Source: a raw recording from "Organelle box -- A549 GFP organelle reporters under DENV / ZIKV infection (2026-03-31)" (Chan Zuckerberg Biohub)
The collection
Live A549 human lung adenocarcinoma cells, each well carrying one GFP-tagged organelle marker, were imaged in 3D every 6 h on a spinning-disk confocal under Dengue virus, Zika virus or no infection. With this marker there are 9 Dengue fields (well C6), 9 Zika fields (D6) and 17 uninfected fields (A6, B6).

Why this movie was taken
It is one uninfected control field, from well A6, for comparison with the infected wells; no virus was added. It was not chosen for what it shows and may be uneventful. Left: GFP-tagged RAB11A, a marker for recycling endosomes, as a maximum projection that may not span the full cell depth. Right: label-free phase, one plane of a volume reconstructed from brightfield. There are 4 frames, at 0, 6, 12 and 18 h after the first; 0.352 µm per pixel. Fluorescence is reduced in size and shown at gamma 0.7 with fixed contrast; the brightest parts can saturate. Bleaching, drift and focus are uncorrected. Cells can move, divide or detach unseen between frames, and fields of one well may overlap.

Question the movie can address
Without virus, do the RAB11A signal and the cells' number, shape and arrangement change over 18 h, and if so how?

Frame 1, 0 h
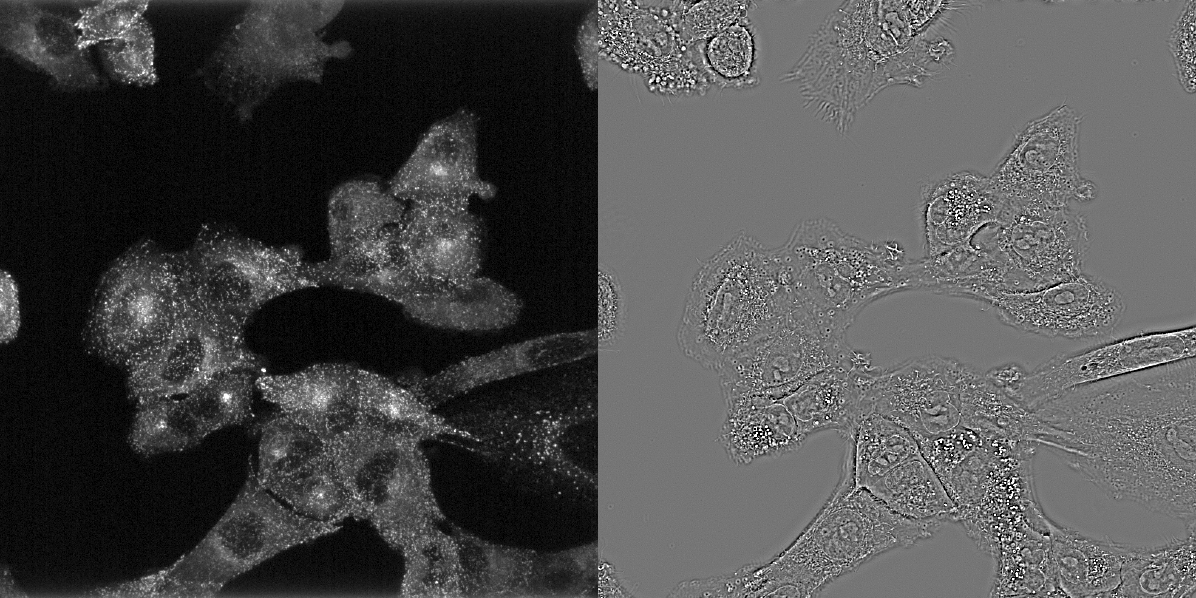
These A549 lung epithelial cells are sorting and recycling membrane through RAB11A endosomes, and no virus is present to disturb them. In other work, GTP-bound RAB11A on these vesicles recruits effectors that link them to motors: dynein gathers them near the centrosome, while kinesins and myosin V carry them outward to return receptors such as the transferrin receptor, as well as adhesion proteins, to the plasma membrane. GDP-bound RAB11A is held in the cytosol, which probably accounts for part of the diffuse haze.

Both pools are visible now. Several cells hold a compact bright focus beside the nucleus, as expected of a pericentrosomal recycling compartment, and many puncta are spread out to the cell margins. Dark nuclei exclude most of the marker; puncta projected over them probably lie above or below. Marker level differs between neighbours, and one large, very flat cell has sparse, coarser puncta over little haze, so expression or cell thickness varies.

The cells are subconfluent, joined in islands by thin bridges, with thin spread margins facing open substrate. Nuclei with nucleoli are intact, and some cells are packed with refractile granules, possibly lipid droplets or lamellar bodies. The coming frames test how far growth and migration alone change this baseline.

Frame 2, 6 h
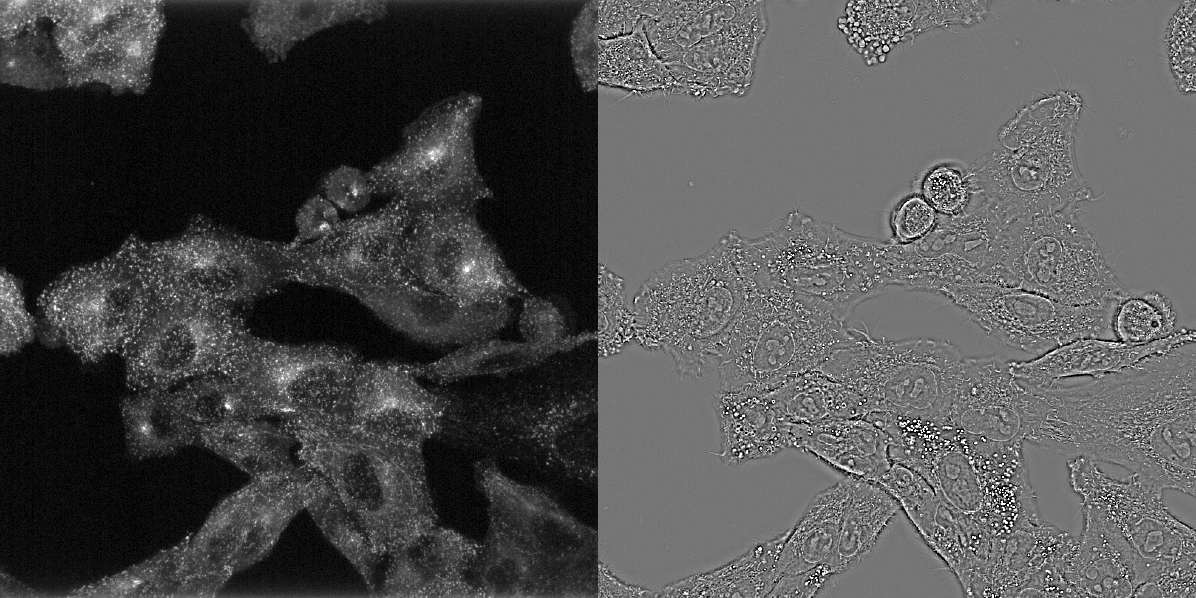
The epithelial cells have kept migrating and spreading, and at least one has probably divided, while their recycling system keeps its mix of central foci and scattered puncta. Two adjoining rounded cells, each about 15 µm across, now sit where a compact, granule-rich cell lay at 0 h. They are probably its daughters, though the division happened unseen. Each has a RAB11A focus, as expected if the pericentrosomal compartment is re-forming: in other work, RAB11 endosomes gather at the mother centriole and help move the centrosome toward the bridge before abscission (PMC8933627). In the lower island's long arm, two nuclei lie side by side where one lay, possibly another division. A third round cell, alone beside the elongated cell, could be in mitosis or detaching.

The left-hand cells have pushed into open substrate, and the cleft between them and the lower island has closed, probably through protrusion and new adhesion. RAB11A puncta reach the advancing margin, where they may supply integrins and membrane, but this does not show delivery. The two small cells beside the former cleft keep compact foci, whereas no comparable focus remains where two lower-island cells held them, so layout changes cell by cell. Faint marker strands arc past the granule-packed cell's nucleus, perhaps recycling tubules. At the upper field edge a cell margin bears bleb-like spheres, and its fate is open.

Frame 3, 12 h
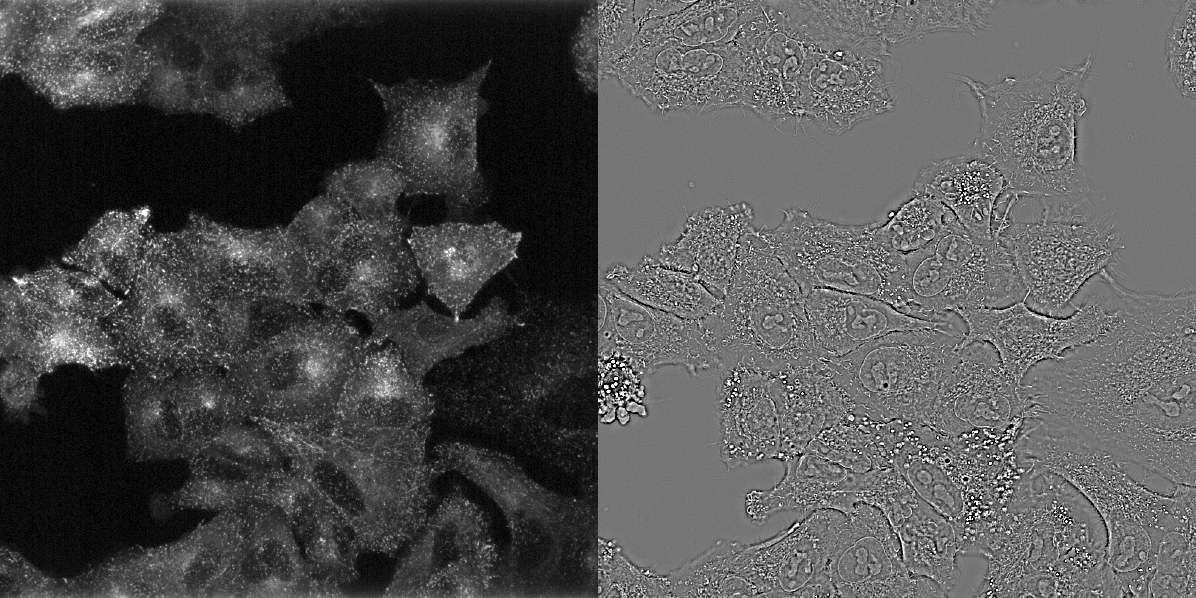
The epithelial cells are closing gaps by spreading and probably by division, while RAB11A takes on new layouts in a few of them. The two rounded cells have flattened side by side and joined the island, which supports their being daughters re-adhering after mitosis. At the left edge, two small cells separated by a narrow cleft now lie about where one broad cell was. They may be another daughter pair, although an incoming neighbour could also explain them. The lone round cell is no longer recognisable, so whether it respread, divided or detached is unknown.

RAB11A is now concentrated at the outer tips of these left-hand cells and at the corners of a triangular cell that has drawn away from its neighbours; many others keep perinuclear clusters. This probably reflects endosomes delivered to protrusions or held at retracting margins. Compact cells at the upper corner had similar bright margins at 0 h and had lost them once spread at 6 h, which favours a link to cell shape. The two small cells' foci are dimmer but still compact, while mean marker level across cells is unchanged, so bleaching alone is unlikely.

In the granule-packed cell, strands about 25 µm long run from a tapered corner, probably tubules or aligned vesicles. A cell with bleb-like spheres has appeared at the left edge; blebs accompany spreading and cytokinesis as well as apoptosis (PMC6391022). At the upper edge, thin spread margin lies where blebs were at 6 h.

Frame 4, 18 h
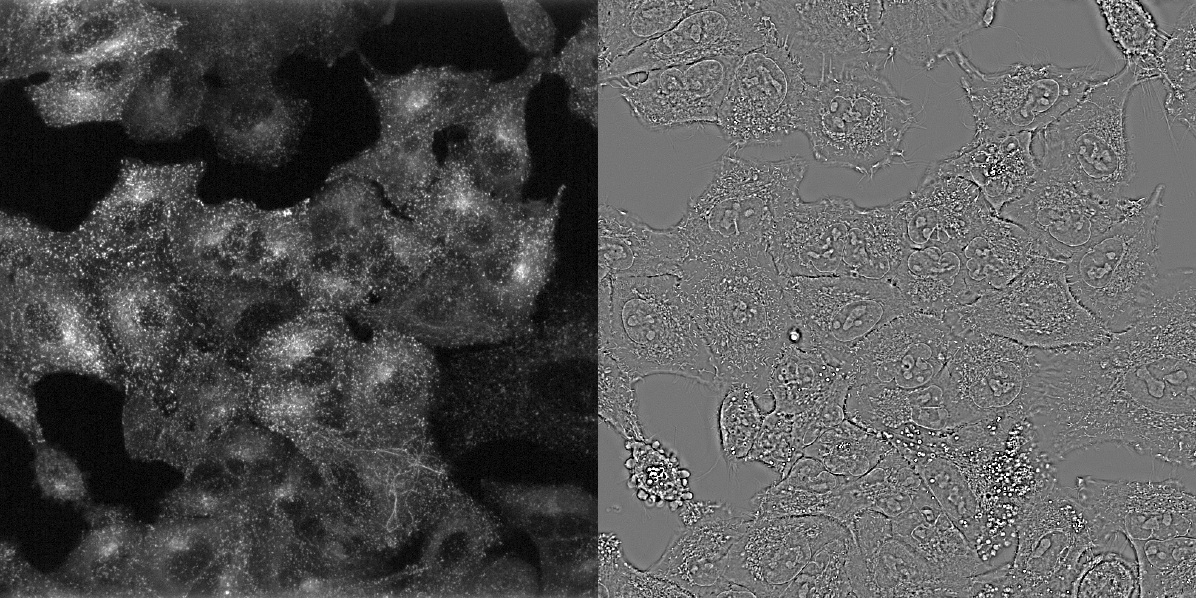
The epithelial cells are knitting into a more continuous sheet that covers well over three-quarters of the field, and most keep RAB11A clustered beside the nucleus as at 12 h. Two nucleated cells now lie where the triangular cell stood, and two more replace the broad cell above it; both are probably daughter pairs, though a neighbour could have moved in. In the island's middle, two nuclei, each with its own RAB11A cluster, replace one. The elongated cell has flattened into the gap, leaving only small clefts.

The bright tips of the triangular and left-hand cells are gone, so that RAB11A was probably tied to transient protrusion or retraction, and a bright patch has appeared at another free margin. The small cells' foci have weakened further while mean marker level across cells is steady, so local reorganisation or focus is likelier than bleaching alone.

In the granule-packed lower cell, the strands have brightened and branch from a node near its outer margin, with arms about 25 µm long. They may be recycling tubules: in other work the RAB11-binding protein WDR44 labels some tubular endosomes (PMC7199855). Membrane folds or fibres cannot be excluded. A rounded cell with bleb-like spheres at lower left, perhaps the one seen at 12 h, still holds RAB11A haze and a small focus; it could be stressed, dying or merely rounded. A smoother round cell at the lower edge, about 20 µm across, may be in mitosis. Without virus, layout varies with cell shape and probably division.

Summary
RAB11A recycling endosomes return internalised receptors and adhesion proteins to the surface. In other work, motors gather them near the centrosome or carry them outward. At 0 h the A549 cells held both pools, compact juxtanuclear foci and scattered puncta, in subconfluent islands. By 6 h cells had spread over open substrate and closed a cleft. Two rounded cells, probably daughters, each showed a RAB11A focus, and by 12 h they had flattened into the island. At 12 h marker was concentrated at the tips of small left-hand cells and the corners of a retracted triangular cell, while many cells kept perinuclear clusters. By 18 h spread, nucleated cells occupied those places and that tip signal was gone. In the granule-packed cell, strands already faint at 6 h and clearer at 12 h had become a bright branching array. The system thus kept its two-pool organisation while individual cells rearranged it, probably as they divided, moved and re-adhered. No delivery or division was directly seen.

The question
Partly answered. Cell number, shape and arrangement clearly change without virus: recognisable nuclei and rounded cells rise from roughly 25 to 45 by eye, cell cover rises from about half the field or less to well over three-quarters, and islands merge. Two other uninfected fields filled in similarly. Division probably contributes (best supported by the rounded pair at 6 h that had flattened by 12 h), but immigration across the field edge cannot be separated from it. RAB11A layout changes cell by cell: foci fade in some cells, tips brighten at 12 h, and one cell builds strands. Mean marker level within cells falls only about 4% over 18 h (5–9% in the other two fields), so there is no large change in signal. Puncta contrast declines about 12% (6–10% in those fields), which cell flattening, focus or bleaching could explain. A small change in RAB11A amount is therefore unresolved. Six-hour gaps hide the transitions, and one field cannot define the well's normal range.

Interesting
1. RAB11A strands occur in the granule-packed cell from 6 h and by 18 h converge on a node near its outer margin, with arms about 25 µm long. The granules were there at 0 h, and no clear contraction or shedding accompanies the strands. They could be recycling tubules, or membrane folds and fibres. I am unsure. I saw no such node in two other uninfected fields at 18 h. Imaging every few seconds with tubulin and membrane labels, then nocodazole, would separate these.

2. RAB11A enrichment at cell corners and tips at 12 h was mostly transient, and compact upper-corner cells with bright margins at 0 h had lost them once spread at 6 h. It may mark local recycling that supports protrusion, or endosomes trapped in retracting margins. The enrichment is clear; its cause is not. Minute-scale imaging with integrin recycling assays and dominant-negative RAB11A would test it.

3. Bleb-like spheres appear on a cell at the upper edge at 6 h, at the left edge at 12 h and lower left at 18 h; the last two may be one cell. Thin spread margin lay at the upper site by 12 h, so blebbing may be reversible rather than death; blebs also accompany spreading and cytokinesis in other work (PMC6391022). Whether these cells are dying is open, and they could confuse infected comparisons. Annexin V and caspase-3/7 reporters across the uninfected fields would measure how often blebbing means death.

